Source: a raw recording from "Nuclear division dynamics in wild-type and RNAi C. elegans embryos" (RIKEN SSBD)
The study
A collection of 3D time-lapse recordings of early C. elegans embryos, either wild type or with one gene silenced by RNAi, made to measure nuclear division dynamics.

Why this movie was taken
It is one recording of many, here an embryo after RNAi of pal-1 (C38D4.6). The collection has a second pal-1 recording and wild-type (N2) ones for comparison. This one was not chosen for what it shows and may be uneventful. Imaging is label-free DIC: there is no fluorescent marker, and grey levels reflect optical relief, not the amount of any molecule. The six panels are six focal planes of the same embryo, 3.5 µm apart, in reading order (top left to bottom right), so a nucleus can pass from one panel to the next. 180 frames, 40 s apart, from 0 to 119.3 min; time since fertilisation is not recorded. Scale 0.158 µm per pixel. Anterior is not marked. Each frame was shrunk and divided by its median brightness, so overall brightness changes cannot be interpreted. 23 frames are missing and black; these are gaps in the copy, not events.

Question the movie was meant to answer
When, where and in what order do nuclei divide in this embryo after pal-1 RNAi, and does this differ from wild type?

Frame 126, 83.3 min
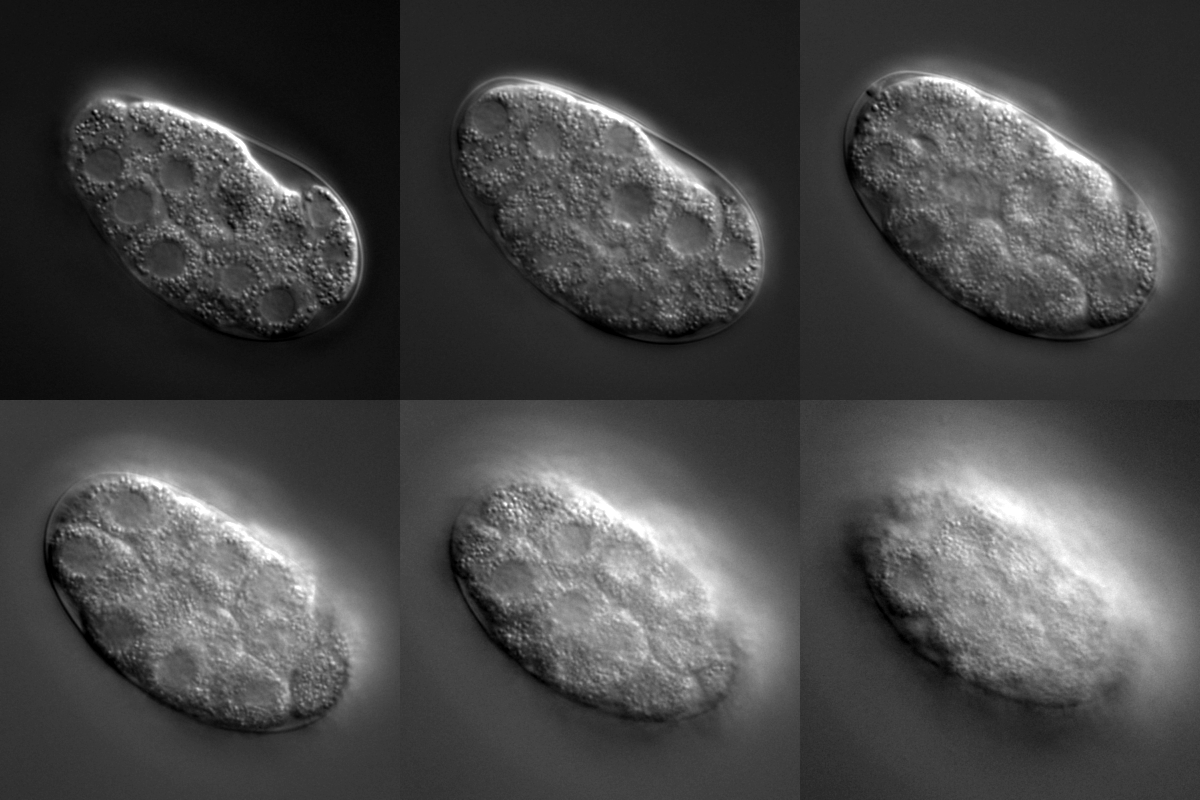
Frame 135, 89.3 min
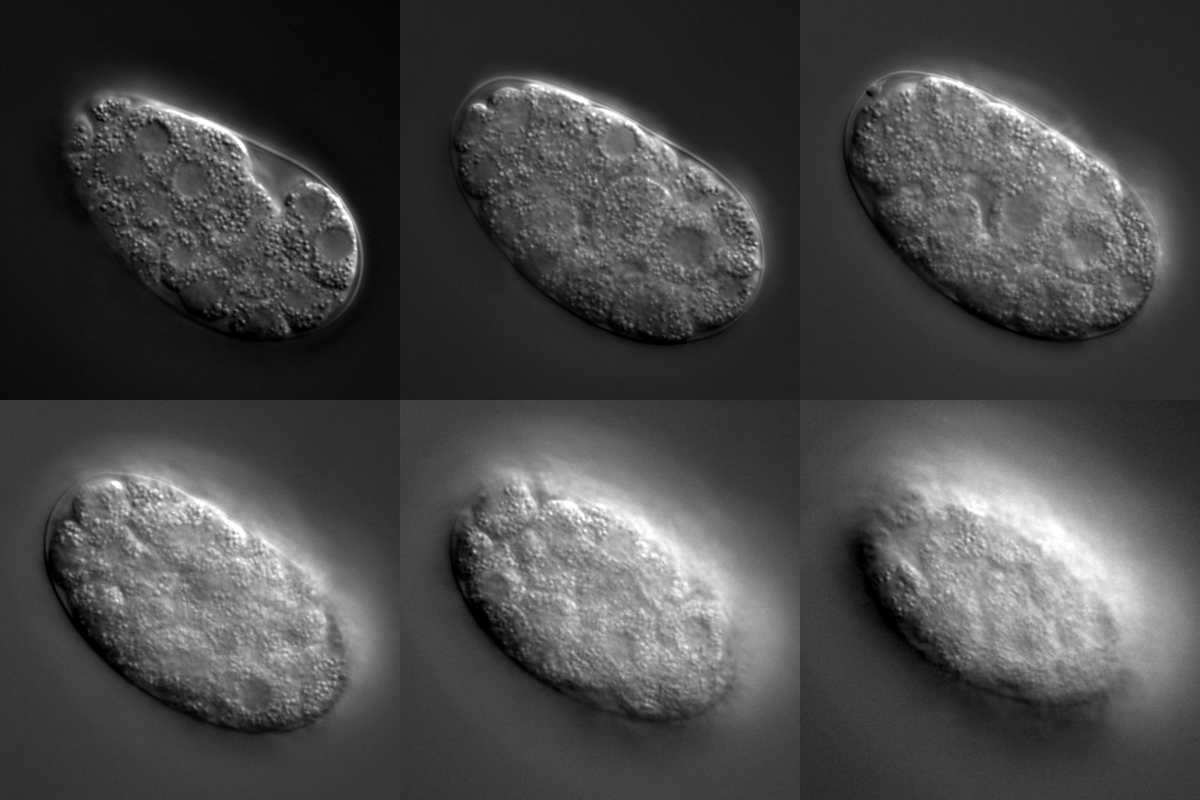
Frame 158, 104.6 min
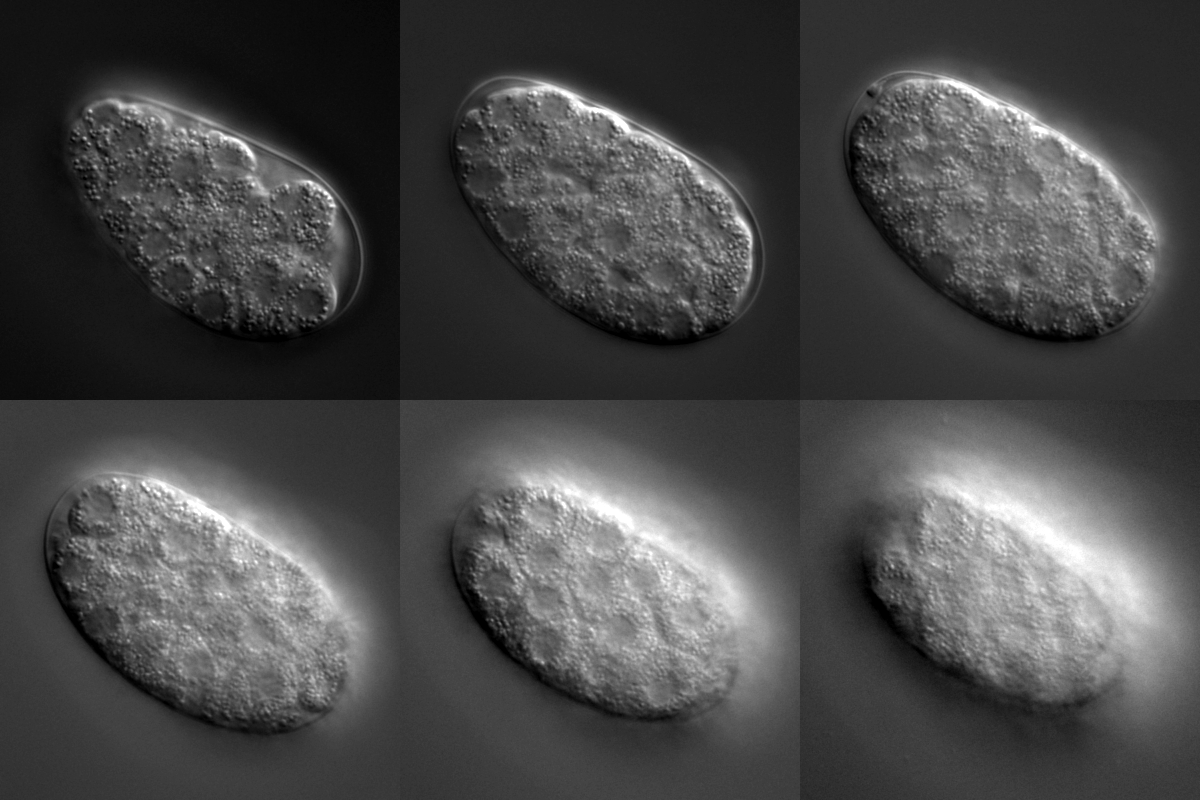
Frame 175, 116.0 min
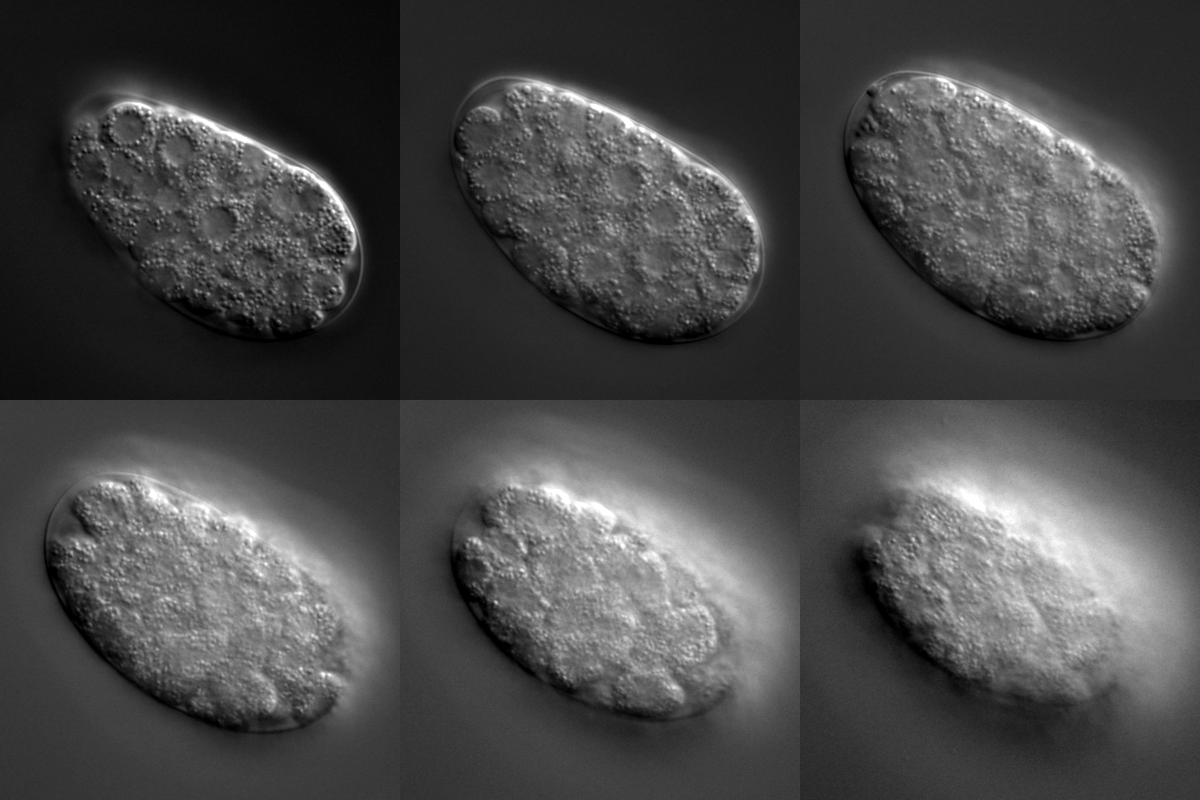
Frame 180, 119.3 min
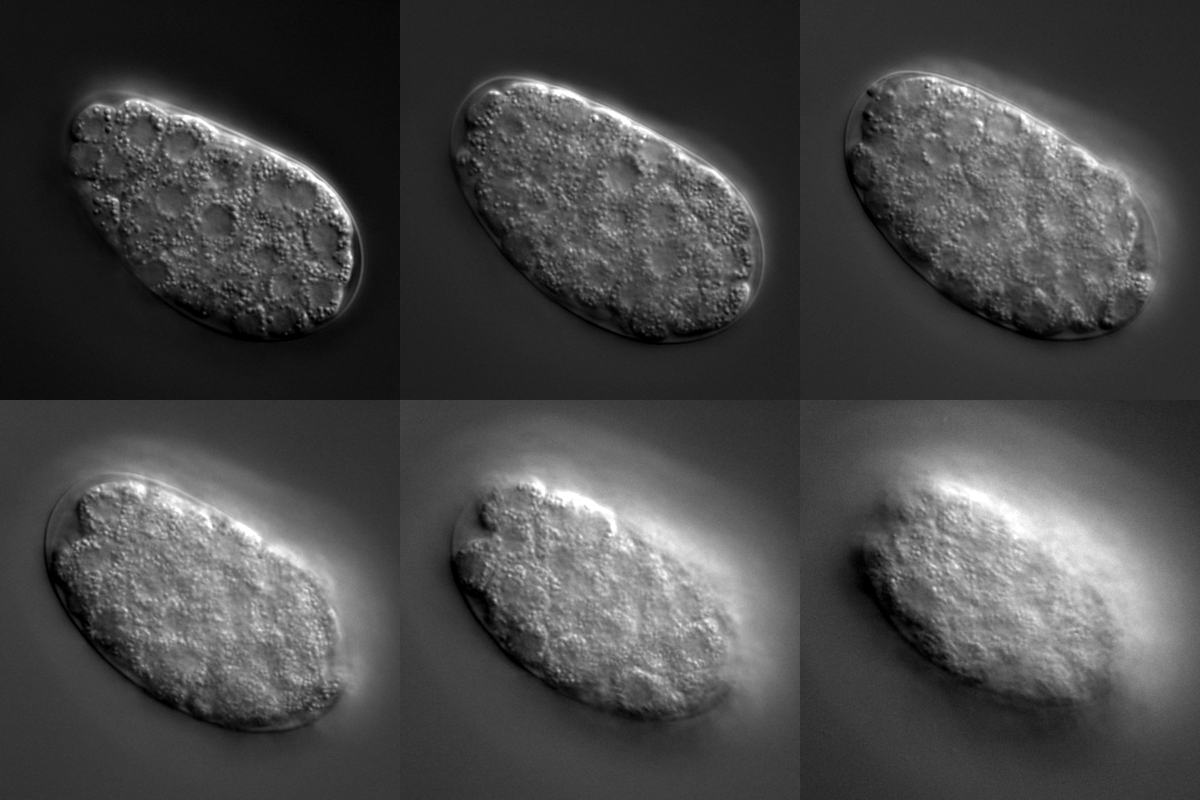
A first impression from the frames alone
The ventral ingression gap stays open long after Ea and Ep have entered mitosis. Seen: the notch deepens from about 80 min and is still open at 105–112 min. It is flush only by about 115–116 min, although the Ea and Ep nuclei fade at about 91 and 94–96 min. The next deeper plane largely fills by 89 min, so the gap is a shallow surface pit. Established: in wild type Ea and Ep internalise before dividing, and neighbouring MS, P4 and AB cells cover them. Inference: ingression and surface covering may be separable here. The covering cells or the P4/D side could be slow, or the gap could be reopened by D and MS-descendant mitoses. A posterior contribution would matter because pal-1 acts in D. A normal pit, or one exaggerated by this embryo's orientation, is the simplest alternative.

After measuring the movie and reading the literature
Belly pit outlasting gut-cell division is probably normal
In this worm embryo a pit on the belly stays open about 24 minutes after the first gut founder cell starts dividing; the one normal embryo that could be measured also keeps a smaller pit open after that division, so this is probably ordinary gastrulation, though too few embryos were measured to exclude a small effect of silencing pal-1.

At the start of C. elegans gastrulation the two gut founder cells, Ea and Ep, sink in from the ventral surface and neighbours close over them. The first reader saw a ventral pit still open well after these cells began dividing, and asked whether covering might be separable from ingression after pal-1 RNAi.

Missing tests come first: there is no wild type in the same orientation, no membrane marker and no measure of knockdown. The comparison rests on one measured wild type and two pal-1 embryos.

The observation holds in this one movie. In the shallowest plane the pit opens at about 80 min, is deepest at 92-100 min (about 7.7 um by eye at 98.7 min) and is nearly flush by eye at about 115-116 min, although the trace still reads a small residue. Ea's nucleus is gone by about 91 min and Ep's by about 94-95 min, a lag of about 24 min. In the plane 3.5 um deeper, cells cover the E cells by 88-92 min. The late pit is thus shallow and off the midline, and I saw no E cell exposed at mitosis; the floor of the shallow pit was not identified. The pit is visible in raw single planes, so averaging did not make it, but oblique sectioning could exaggerate it.

A pit outlasting E mitosis does not need RNAi. In 1 of 1 measured wild types (030213_03) the E nuclei fade at about 86-89 min, the notch is open at 93-99 min, and a residue of about 1 um lasts to about 108 min. A second wild type, 030306_01, probably does likewise but was not measured.

Some measurements go the other way. The main pit is about twice as deep as the wild-type one and shrinks more slowly. The second pal-1 embryo first closes early, at 93-95 min, but has a notch of about 3 um again at 100-112 min, larger than the wild-type residue then. A small pal-1 effect on filling or reopening is therefore unproven rather than excluded. Cell names and the causes proposed (mounting, individual variation, neighbour divisions) are inference.

Published imaging shows wild-type endoderm sealed by neighbours, briefly resurfacing when AB cells divide, and a cleft persisting until the 350-cell stage (PMC3583717). The usual criterion for defective ingression is an uncovered E cell at division (PMC10081768), which a pit alone does not meet. What remains unreported in the passages I read is only the lag in DIC. The record does not mention the pit, and the source paper was not found. Verdict: real, probably ordinary, low interest.

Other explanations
1) Loss of pal-1 in C/D lineages slows or deepens surface filling: about 8%. For: the main pit is the deepest measured, slower to shrink than N2, and pal-1 #2 has a late notch at 100-112 min. Against: pal-1 #2 first closes at 93-95 min, earlier than N2; only 2 pal-1 and 1 measured N2 embryo.
2) Real ingression defect (E daughter exposed at mitosis), not tied to pal-1: about 5%. Against: p1 is covered by 88-92 min, before or at Ea loss. Not excluded: the floor of the p0 pit was not identified.
3) Neighbour divisions (presumed MS and D/P4 descendants) hold the pit open or reopen it: a possible contributor (about 40%), not exclusive of the main explanation. For: the notch returns in pal-1 #2; published resurfacing on AB division. Against: the main pit is continuous, with no closure then reopening. Neighbour divisions were not timed against pit depth, so this is untested.
4) Optical, averaging or segmentation artefact: about 1%. Cavity, rim and eggshell are sharp in raw p0 frames.

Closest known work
Nearest: PMC3583717 (opened in passages): Ea/Ep are sealed by a rosette of MS, AB and P4 extensions in wild type (13 of 13); dividing AB cells retract, endoderm resurfaces and reseals; P4 blebs towards the gastrulation cleft; the remaining cleft closes by the 350-cell stage. Same: ventral opening, progressive covering, reshaping by neighbour divisions. Differs: fluorescent markers, no pal-1, and in the passages read no pit depth against E mitosis. What is left as new is only that lag in DIC, from one wild type and two pal-1 embryos.
PMC10081768 (opened in passages): a gastrulation defect is Ea or Ep dividing before being fully covered; not seen in the control embryos of its figures, 25% after afd-1 RNAi. Same: DIC and timing against E division. Differs: scores exposed cell surface, not a pit.
PMC10016700 (opened in passages): ventral cleft closes at 230-290 min post-fertilisation; defects in srgp-1. Differs: a later cleft.
PMC7181193 (abstract opening only): pal-1 mutants have later ventral epidermis cell-positioning defects; the opening shown does not mention Ea/Ep.

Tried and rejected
Whole-embryo texture segmentation captured the eggshell and was discarded. The first depth script crashed after drawing overlays; a rerun limited to the notch window worked, but under-reads under bright rims (near zero at main frame 121, where a shallow pit is visible) and gives a late 2-3 um reading in the main movie's last bin that the eye does not confirm in p0. N2 030228_03 was viewed: a space near the posterior at about 78-86 min, cells not matched. N2 030306_01 was not measured (blurred deepest planes). N2 070111_02 starts earlier and was not scored. An earlier wording, that the two pal-1 embryos lie on either side of wild type, was withdrawn because the later notch in pal-1 #2 speaks against it.

